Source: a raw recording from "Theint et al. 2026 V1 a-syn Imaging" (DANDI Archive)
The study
Lewy body dementias involve alpha-synuclein aggregates in cortical neurons and impaired visual perception. Thy1-jRGECO1a mice were injected in primary visual cortex (V1) with alpha-synuclein pre-formed fibrils, which seed aggregates, or a control solution, then imaged awake through a cranial window over the following months. The study asks how this pathology affects spontaneous and visually evoked activity.

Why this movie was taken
It is one of many recordings across mice, months and conditions (black screen or drifting gratings). This one is spontaneous activity before a black screen, 6 months after injection, awake and head-fixed; the file does not say which injection was given. The red calcium indicator jRGECO1a brightens in neurons and their processes when they fire; it does not report aggregates. Left: fluorescence in upper-layer V1. Right: same field, rise above each pixel's 30th percentile in the clip, 0% (black) to +62% (white), smoothed; faint flickering grain is photon noise. Pixels 1.1 µm. 150 frames, 0.4 s apart (0 to 59.6 s), each averaging four raw frames taken at 10 Hz, so brief events are blunted. Excerpt of a 3000-frame recording. Frames are rigidly aligned; motion in depth remains and bleaching is uncorrected.

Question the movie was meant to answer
Without a visual stimulus, which cells or processes show calcium rises, how often, how strongly, and are any rises shared across the field?

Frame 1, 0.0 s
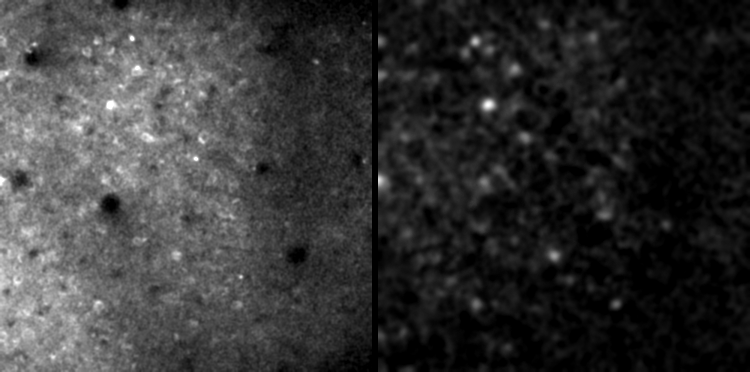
Upper-layer V1 in this awake mouse is a dense mesh of excitatory neurons, mostly pyramidal in Thy1 lines, whose cell bodies sit among their own and their neighbours' dendrites and axons. When a neuron spikes, voltage-gated channels admit calcium, which binds jRGECO1a and brightens it; pumps and buffers then clear it fast, and in V1 of Thy1-jRGECO1a lines the signal halves in under 0.2 s (PMC6181368). Somata appear as small rings or spots, since the indicator is largely kept out of the nucleus, within a diffuse glow from neuropil. The round dark gaps are probably penetrating vessels, which carry no indicator.

With the screen black, activity must come from recurrent cortical, thalamic and state-related input. The recording probes how that ongoing firing is distributed six months after injection; neither the injection given nor any aggregate can be read from it.

At the outset activity is sparse. One soma-sized source is strongly above its baseline, another is elevated at the edge of the tissue imaged, and ten to twenty others are modestly raised, while most of the neuropil stays near baseline. The strongest cell has probably just fired a burst, though one frame cannot show whether its calcium is rising or falling. The dimmer flank has less indicator signal, so its quiet is weak evidence of silence.

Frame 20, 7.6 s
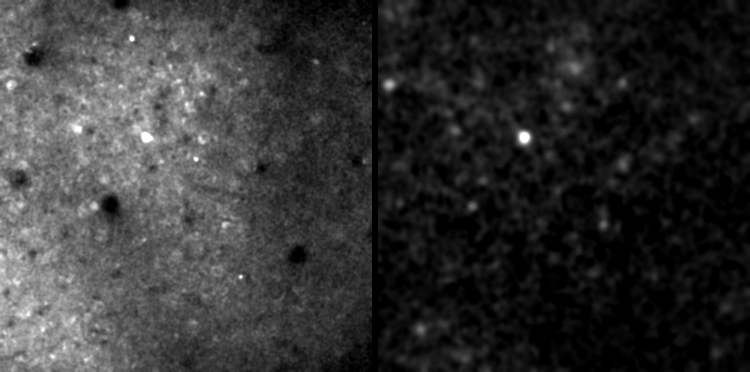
Firing passes among different small sets of neurons, and twice the surrounding neuropil brightens across the whole field. The cell that was strongest at the outset is near baseline by 1.2 s, elevated again at 2.0 to 2.8 s and quiet by 4.0 s, which fits separate spike bursts with calcium cleared in between. Two touching cells peak at 1.2 s, and two others on the opposite side of the field at 2.4 s. Each pair soon fades, so neighbours can be active together, perhaps through shared input.

One neuron fires repeatedly: raised at 1.2 s, near baseline at 4.4 s, raised from 5.2 to 6.4 s, back to baseline by 7.2 s, then the strongest source at 7.6 s. The full return to baseline makes this last rise a fresh burst. A cell beside a large vessel is raised at 4.0 to 4.4 s and fades over the next second or so, longer than clearance alone should take, so it probably keeps firing.

Neuropil rises about 7% at 2.4 s and about 10% at 5.6 to 6.0 s, in both flanks, then falls slightly below its usual level at 6.8 s. Resting cell outlines and small steady spots hold their contrast, so this is probably shared synaptic and axonal calcium rather than movement in depth.

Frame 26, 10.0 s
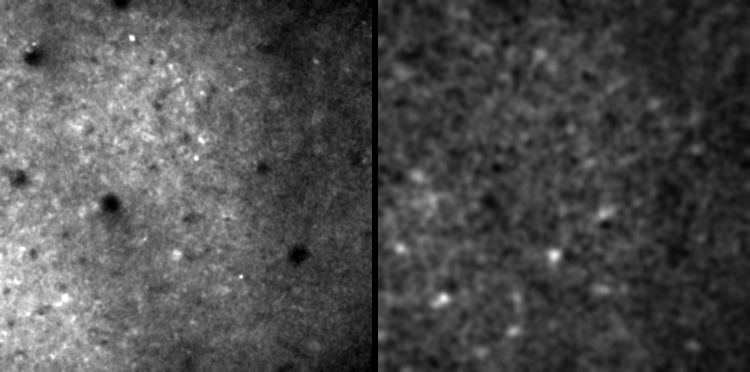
The mesh of dendrites and axons now brightens together as V1 moves from local activity into a shared rise. Neuropil sinks to a low around 8.8 to 9.2 s, then climbs through 9.6 s to about 12% above its usual level at 10.0 s across the field. Large vessels stay dark, so extra light added everywhere is unlikely, and resting outlines and small steady spots hold their contrast, so movement in depth is not needed to explain it. Synchronous synaptic and axonal calcium fits best; coherent neuropil signals over hundreds of micrometres are known from mouse V1 (PMC5519560). A change in arousal could be the drive, but it is not measured here.

Individual neurons still differ: two well-separated somata brighten by 9.6 s and are among the strongest at 10.0 s, probably from continued spiking, while the earlier dominant cell is near background.

That cell fades by 8.4 s, is quiet at 8.8 s and returns at 9.2 s, together with a tissue-edge cell that was also raised at 7.6 s. With the imaged plane steady, this recurrence probably means the cells fired again, and they may share input.

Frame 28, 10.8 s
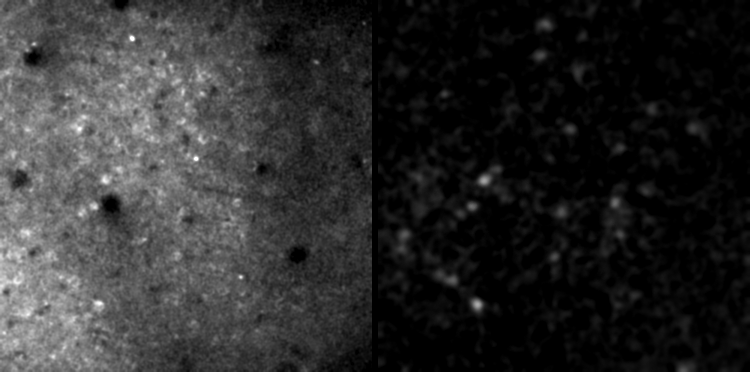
The shared rise ends abruptly: neuropil stays raised at 10.4 s, then drops by about 12% to just below its usual level across the field by 10.8 s. jRGECO1a in these Thy1 lines halves in under 0.2 s in V1 (PMC6181368), so calcium clearance can account for such a fall once firing and synaptic input stop. Resting somatic outlines, small steady spots and vessels all keep their place and contrast, which argues that V1's shared drive ended rather than that the plane shifted.

The active neurons also turn over. The two strongest somata at 10.0 s weaken by 10.4 s, one to about a quarter and the other to about half, when a well-separated soma, only slightly raised before, becomes a bright ring beyond the top of the scale. That form fits somatic calcium from a spike burst, and by 10.8 s the ring has decayed to under a third, as expected for a burst shorter than the sampling interval.

Beside a large vessel, one cell peaks at 10.4 s and fades as two neighbours brighten. Each changes in place, so this is probably local sequential firing.

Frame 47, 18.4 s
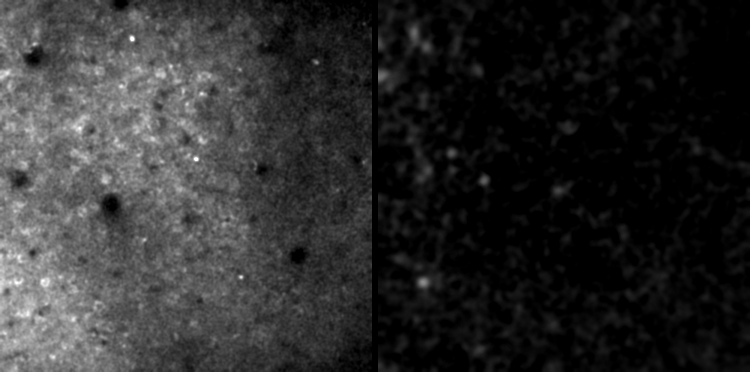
V1 returns to sparse, unsynchronised firing, with one neuron active repeatedly, and passes through a field-wide lull. At 12.0 s three well-separated somata are strongly raised together: one beside the large vessel, one in the bright central tissue and one farther away, with a weaker fourth in the dim flank. They part by 13.2 s: the distant cell is near baseline, the perivascular cell is fading and the central cell is still the highest of the three. Unequal durations in place suggest separate spike trains, the central cell firing longest.

The central cell is near baseline at 14.4 s, weakly raised at 16.0 s, strong at 16.8 to 17.2 s and low by 18.0 s, so its two bouts are roughly 4 s apart. Elsewhere, different somata are raised at 14.4, 16.0 and 18.4 s.

Neuropil falls about 10% below its usual level at 15.2 s, evenly across the field, and recovers over roughly a second and a half. Almost no soma is strongly active at the low, while resting outlines and small steady spots stay sharp. This is therefore probably a real pause in synaptic and spiking activity, a withdrawal of shared input rather than a loss of focus. By 18.4 s firing is again sparse.

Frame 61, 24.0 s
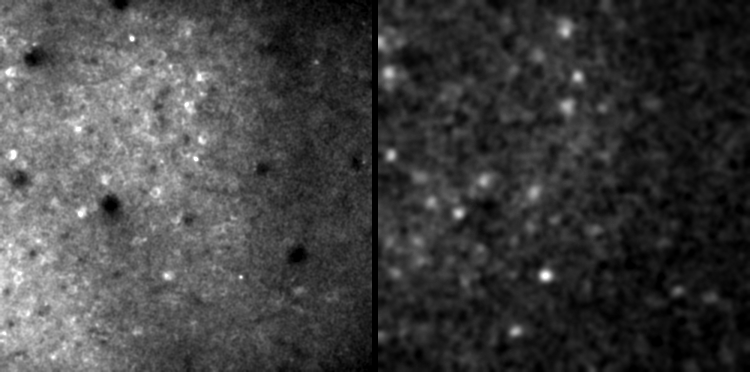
Firing waxes and wanes in this stretch, with a different mix of neurons each time. About ten somata are raised at 19.2 s, few at 21.2 s, and more than two dozen sources by 24.0 s, including a weakly raised neighbouring pair in the dimmer flank. Neuropil climbs step by step from 22.4 s to about 7% above its usual level at 24.0 s, so shared drive, perhaps related to arousal, is probably lifting many cells toward threshold. The groups at 19.2 and 23.2 s overlap only partly, and resting outlines remain in place, so this is recruitment of different cells rather than one plane returning.

Individual time courses still differ. The dominant soma at 19.2 s stays high to 20.4 s, falls by 20.8 s, rises again at 23.2 s and is gone by 24.0 s, consistent with two bouts about 4 s apart. A perivascular cell peaks at 21.6 to 22.0 s, when fewer others are raised, and then stays strongly raised until 23.6 s. Because its calcium should halve within a few tenths of a second, this neuron probably fires almost continuously for about 2 s. Beside the same vessel, two adjacent cells are raised together at 19.2 s, but one alone returns at 22.0 s and the other at 24.0 s, so their coupling is loose.

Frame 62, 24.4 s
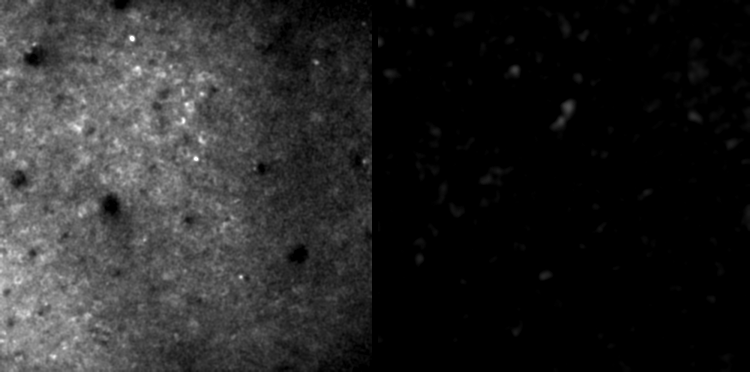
V1 falls almost silent at once: the shared rise collapses within 0.4 s, nearly all the somata raised at 24.0 s fade or disappear, and neuropil drops about 13%, to below its usual level across the field. The calcium signal halves in under 0.2 s in V1 of Thy1-jRGECO1a mice (PMC6181368), so clearance is fast enough if many neurons and their inputs stop together. The resting somatic outlines stay in place, small steady spots keep their brightness and vessels do not move. A shift in depth large enough to carry that many cell bodies out of the plane should have changed those landmarks, so a synchronous cessation of firing is the better reading. Loss of a common excitatory input or a wave of inhibition could cause it; neither is reported here.

The decline is graded in individual cells. The strongest soma falls to about a quarter of its peak, and the long-firing perivascular neuron also to about a quarter, as expected from clearance after the last spikes. One soma in the bright tissue stays modestly raised, with an elongated patch beside it that may be a process or a neighbour. The dim flank shows only faint patches, too weak to interpret.

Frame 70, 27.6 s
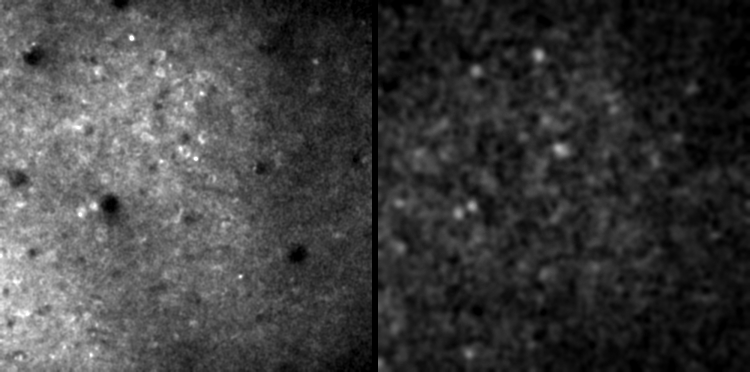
V1 switches in and out of shared activity several times in three seconds, while some neurons fire straight through the swings. Somata and neuropil are up again by 24.8 s. At 25.2 s neuropil falls about 9%, yet three well-separated somata keep rising, which shows neuronal firing continuing against a drop in the surrounding mesh. By 25.6 s more than two dozen sources are raised. Two somata about 50 µm apart at the border with the dim flank are the strongest; one fades by 26.0 s while the other stays high, then falls by 26.4 s. A dim-flank soma instead peaks at 26.0 s and remains raised at 26.4 s, and another rises from 26.4 to 26.8 s. These unequal time courses suggest separate spike trains within a loosely shared active period. One bright soma dims and returns within 0.8 s, long enough for calcium to clear between two bursts.

At 27.2 s somata and neuropil again drop, by about 11% in the upper field but hardly at all in the lower, and at 27.6 s neuropil is about 6% above its usual level. Resting outlines are sharp throughout, so this is probably a regional pause in input followed by a shared rise. Two adjacent perivascular somata are now raised, perhaps through shared input.

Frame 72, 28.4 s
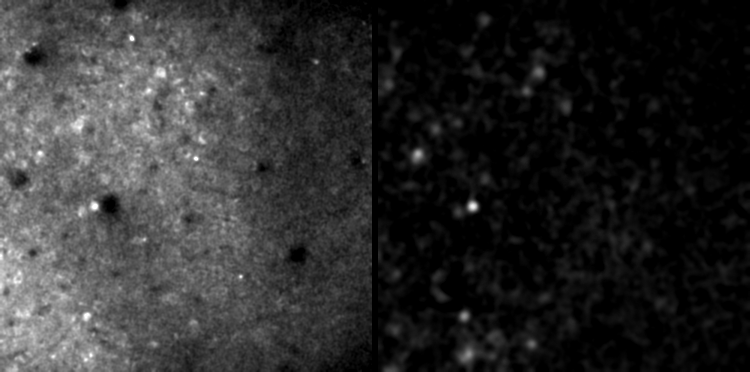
One perivascular neuron fires a fresh burst while its neighbour falls quiet, so the pair raised together at 27.6 s quickly parts. The cell touching the vessel becomes the strongest source by 28.0 s and stays strong at 28.4 s, as the adjacent soma fades to a weak remnant. Their opposite courses, with both still in place and the surrounding outlines unchanged, show separate spiking in touching neurons.

Elsewhere the active set turns over. Neuropil sinks from slightly raised at 27.6 s to just below its usual level by 28.4 s, and a strong soma in the bright tissue decays to under half in 0.4 s and is gone by 28.4 s, about what clearance should give after a brief burst. Against that decline, a soma in the bright flank rises at 28.0 s and keeps rising, and a few others near the lower edge are raised by 28.4 s. Because the plane holds steady, these are probably sparse new firing rather than cells drifting into view.

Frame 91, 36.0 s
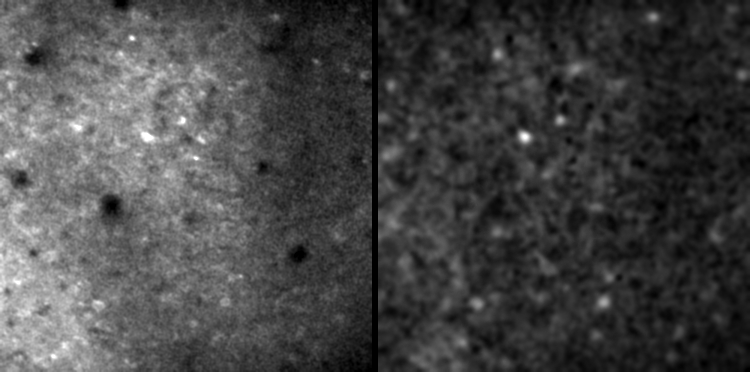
Firing stays mostly sparse, but a small group of neurons in the bright tissue is active together more than once. Two of them are raised at 29.6 s, along with a brighter ring-shaped soma and several weaker cells, and all are near baseline by 30.8 s. One of the two returns at 34.8 s, the ring-shaped soma is weakly back at 35.6 s as the second brightens, and by 36.0 s that second cell is the strongest of them. Staggered onsets favour separate bursts, perhaps with some shared input. Other neurons fire alone in between: a soma in the upper bright tissue bursts briefly at 34.0 s and one in the dim flank at 35.2 s.

The perivascular neuron's burst is over by 29.6 s. It is weakly raised again at 33.6 s, while neuropil dips about 6% below its usual level almost everywhere.

Neuropil then recovers by 34.4 s and is broadly raised, by about 9%, at 36.0 s. Small, steadily bright spots look dimmer in that frame because they are stretched sideways, so the brain probably slid laterally during the exposure. The mouse has probably moved, and the neuropil rise may be the shared synaptic activity that accompanies movement or arousal.

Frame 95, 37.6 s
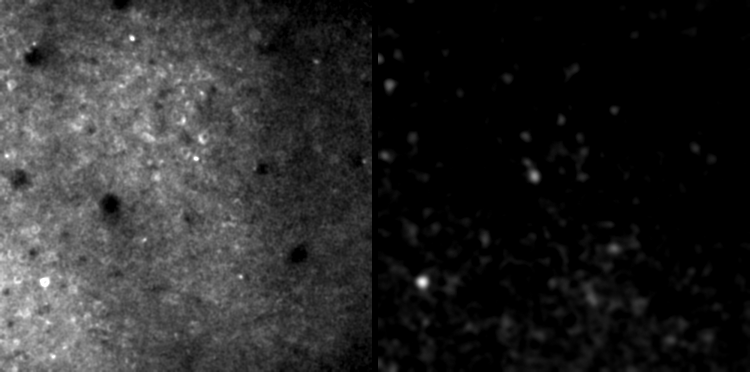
V1 stays active just after the brain movement, with bursts passing through small local groups of neurons before the whole field quietens. As neuropil slips back at 36.4 s, the dominant cell from 36.0 s fades, while a soma in the dim flank doubles its calcium. Two somata beside the large vessel brighten together at 36.4 s, dim by 36.8 s and are near baseline by 37.2 s, consistent with brief shared input. In the bright tissue, two other adjacent cells part: one becomes stronger at 36.8 s as its neighbour fades, better evidence for separate spiking. Fine outlines are slightly altered from 36.0 to 37.2 s, so a small shift of the plane may add to this turnover.

In the bright lower flank, one neuron stays strong from 36.8 to 37.2 s, then nearly vanishes at 37.6 s, while a nearby cell, already raised at 37.2 s, becomes the strongest. The two are tens of micrometres apart and both outlines are in place, so this is a handover of firing. Neuropil falls about 9% in the same step, least in the lower part, as at 27.2 s. The shared input is probably being withdrawn first from the upper field.

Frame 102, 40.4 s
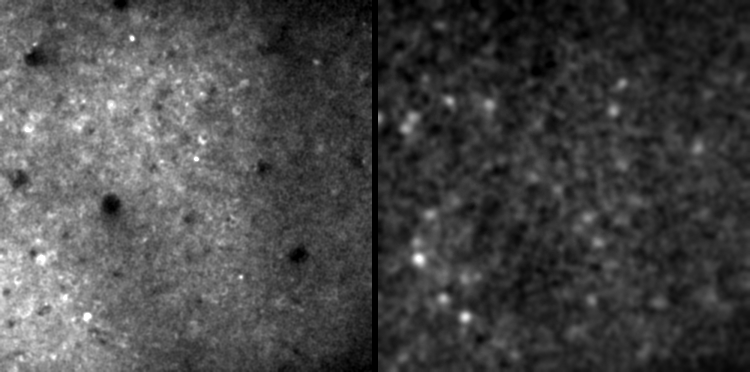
V1 alternates between near-silence and shared activity within two seconds, and a few neurons fire through the quiet. The cell that dominated at 37.6 s is still raised at 38.0 s, when neuropil is about 12% below its usual level everywhere, and is almost gone by 38.4 s; its calcium is clearing after a longer burst. At 38.8 s, with neuropil still low, three well-separated somata brighten strongly, so spiking resumes in single cells before the mesh recovers.

By 39.2 s well over ten sources and neuropil near its usual level are seen, including a source with an elongated extension, perhaps a neuron and its dendrite. They weaken by 39.6 s and almost all are gone at 40.0 s. Resting outlines and small steady spots do not change at these lows, so both lulls are probably real pauses in firing and synaptic input.

At 40.4 s neuropil jumps by about 20% in one step, most in the dim flank, and more than two dozen sources are raised. jRGECO1a can rise this fast, so a synchronous volley of input fits. The strongest somata mostly differ from those at 39.2 s, so each active spell recruits its own set of neurons.

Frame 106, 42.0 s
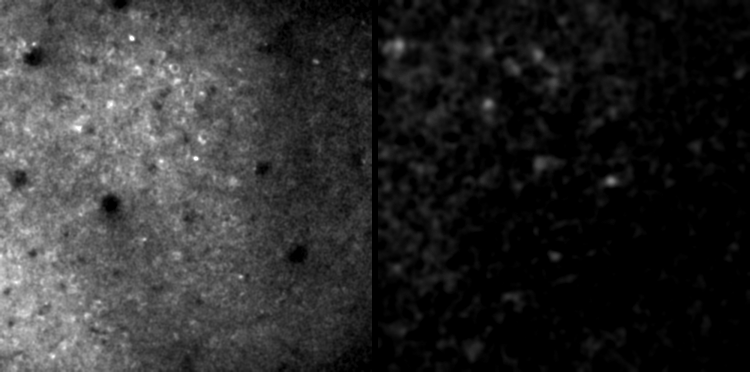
A few neurons fire bursts as the shared activity of 40.4 s drains away over about 1.5 s. Two strong somata in the bright lower flank hold from 40.4 to 40.8 s, then fall to half or less by 41.2 s as other cells, tens of micrometres away, light up. With jRGECO1a halving in under 0.2 s in V1 of these lines (PMC6181368), that exchange needs only that one set stops and another starts.

A soma below the central tissue, barely raised at 40.8 s, dominates at 41.2 s, is about 60% as strong at 41.6 s and weak by 42.0 s. This graded fall in place fits a strong burst that tails off with a few further spikes. A bright-tissue soma peaks at 41.6 s and largely fades within 0.4 s, a briefer burst.

Neuropil sinks steadily from about 10% above to slightly below its usual level, ending lowest in the dim flank and lower field. The earlier drops at 27.2 and 37.6 s spared the lower field, so the shared input does not always leave V1 in the same order. One upper soma raised at 40.4 s weakens through 41.6 s and rises again at 42.0 s, probably a renewed burst.

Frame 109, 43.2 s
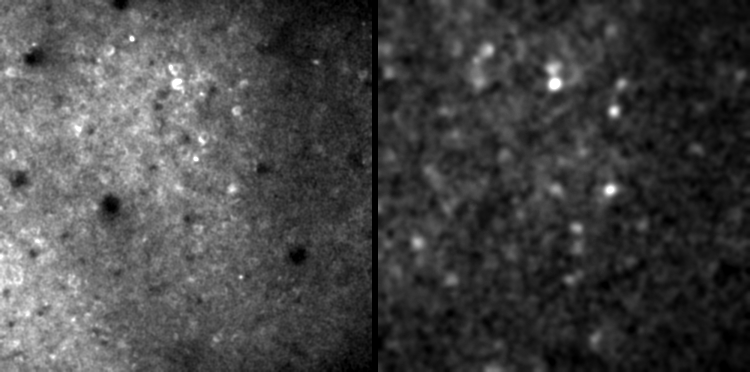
V1 is recruited again: many neurons begin firing together within 0.4 s, and several then follow courses of their own. Overall activity is low at 42.4 s. By 42.8 s about twenty sources are raised and neuropil has climbed about 8%. Many somata stand out as crisp rings, as expected when calcium rises in cytoplasm around an unlabelled nucleus.

The next 0.4 s separates the cells, because they stay in place yet change in opposite directions. In a touching pair in the bright tissue, one soma dims while the other becomes one of the strongest sources. A soma near the dim flank more than doubles, while one in the upper bright tissue falls to about half. These courses favour staggered bursts with partial clearance between, on top of a shared input.

Neuropil keeps climbing through 43.2 s, most in the upper field but also in the dim flank, while small steady spots dim only slightly. A shared synaptic drive to this part of V1 is the likeliest cause; any small depth shift would be a minor addition.

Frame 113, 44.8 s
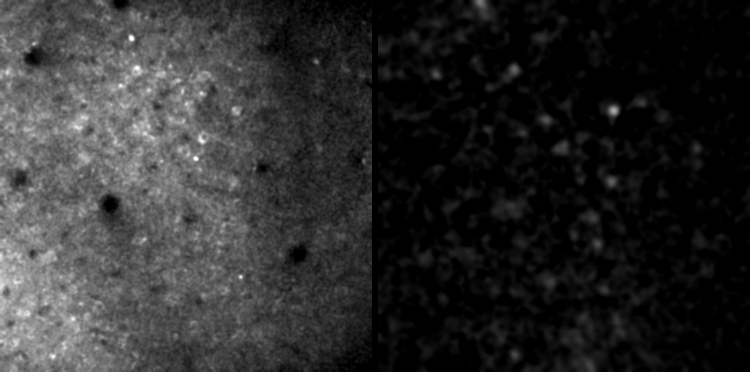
V1 holds a shared active state for more than a second before it lets go, and different neurons carry it in turn. Neuropil stays 6 to 11% above its usual level from 43.2 to 44.4 s. A neuron at the border with the dim flank, strong at 43.2 s, weakens at 43.6 s, climbs at 44.0 s and becomes the strongest source at 44.4 s, when a dim-flank soma peaks as well. The stepwise rise in place fits renewed spiking, and the border cell still keeps over half its rise at 44.8 s.

The touching pair behaves differently: both somata fall to half or less within 0.4 s and do not return when other cells brighten at 44.4 s, as if their bursts simply ended and calcium cleared. A second strong border soma fades too, and the source lit near it at 44.4 s sits about 10 µm away, so it is probably a touching neighbour that fires next. A tissue-edge soma is strongly raised at 43.6 and 44.0 s.

Between 44.4 and 44.8 s neuropil falls by about 12%, least near the lower edge, and most somata fade. Resting outlines and small steady spots are unchanged, so the shared drive has probably stopped.

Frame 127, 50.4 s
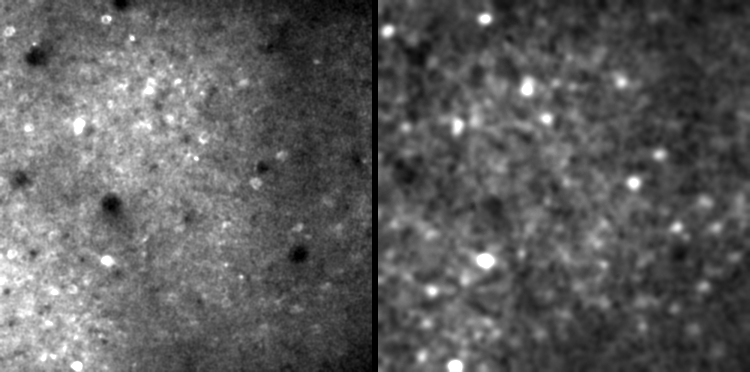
V1 drops to its deepest lull so far, recovers unevenly, and then produces the strongest shared rise of the recording to this point. Neuropil reaches 15% below its usual level at 45.2 s, with only a few somata raised. By 46.0 s the lower field has recovered while the upper field is still low, and at 46.4 s the whole field is about 6% up with several active somata, so recovery appears to spread across the tissue. Activity is then sparse through 48.8 s. At 49.6 s two somata stand out against low neuropil. One is the border neuron that dominated at 44.4 s, which suggests a fresh burst; both have largely cleared by 50.0 s.

At 50.4 s neuropil jumps to nearly 20% above its usual level in both flanks and some twenty somata are strongly raised, several as bright rings, with many weaker sources. Vessels stay dark, so the rise belongs to labelled cells and processes. Fine outlines change and small steady spots blur slightly in this frame, so the brain has also moved. The mouse probably moved or became aroused. In other work arousal first depolarises V1 (PMC5883328), which would fit, but behaviour was not recorded here.

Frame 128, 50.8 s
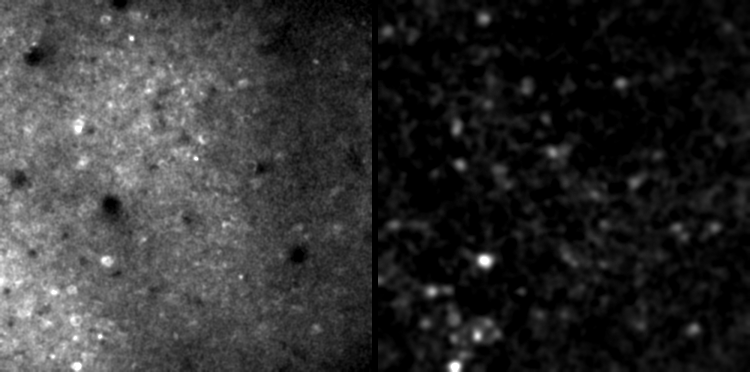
The broad rise ends within 0.4 s, but many neurons still carry calcium from their bursts and some keep firing. Neuropil falls from nearly 20% above to about its usual level, within reach of jRGECO1a clearance once the shared input stops. Fine outlines altered at 50.4 s are still altered now, so the plane has not swung back, and the fall is unlikely to be an effect of movement alone. It is smallest in the bright lower flank, as at 27.2, 37.6 and 44.8 s.

Two neurons resist the decline: the soma below the central vessel, now a clearer ring, and one at the lower edge both stay strong. Without continuing spikes their calcium should have fallen several-fold, so both are probably still firing. Several other somata fall to about half of their 50.4 s level in place, as expected when a burst ends partway through the interval.

A cluster of small sources in the lower flank and two modestly raised somata in the bright tissue are newly distinct. They may be fresh firing or cells brought into the slightly shifted plane.

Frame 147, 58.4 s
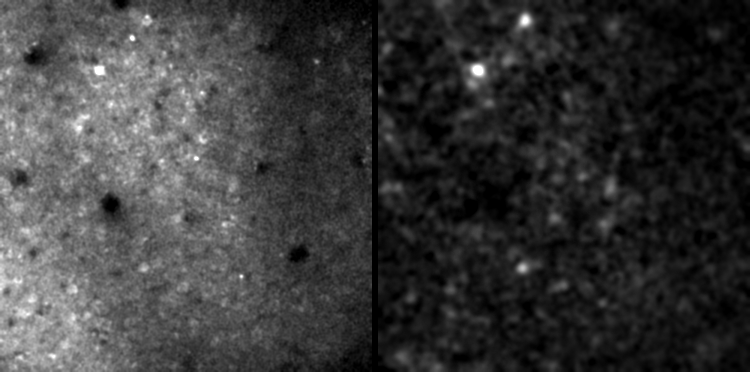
V1 stays unusually active for about 2.5 s after the large shared rise, then falls into its longest lull. Fine outlines remain altered until about 53 s, so the brain is probably still displaced while the animal moves. At 52.0 s upper-field neuropil is raised while the lower field is low. A soma near the upper tissue edge and a ringed cell in the bright tissue are strong then, both fading by 53.2 s. A dim-flank soma peaks at 52.4 s and stays high to 53.2 s, too long for clearance alone, so it probably fires throughout.

Neuropil drops by about 12% at 53.6 s and stays 12 to 13% below its usual level from 54.4 to 55.2 s, lower part included. Resting outlines are sharp again and small steady spots are at full contrast, so this is probably a real withdrawal of activity. One soma in the upper bright tissue still fires at 54.8 s, in the middle of the lull.

Activity returns by 56.0 s, and a brief shared rise at 56.8 s recruits many sources. At 58.4 s another upper bright-tissue soma, not distinct at 57.2 s, exceeds the top of the scale, and a second is strong near the tissue edge: sparse, isolated bursts.

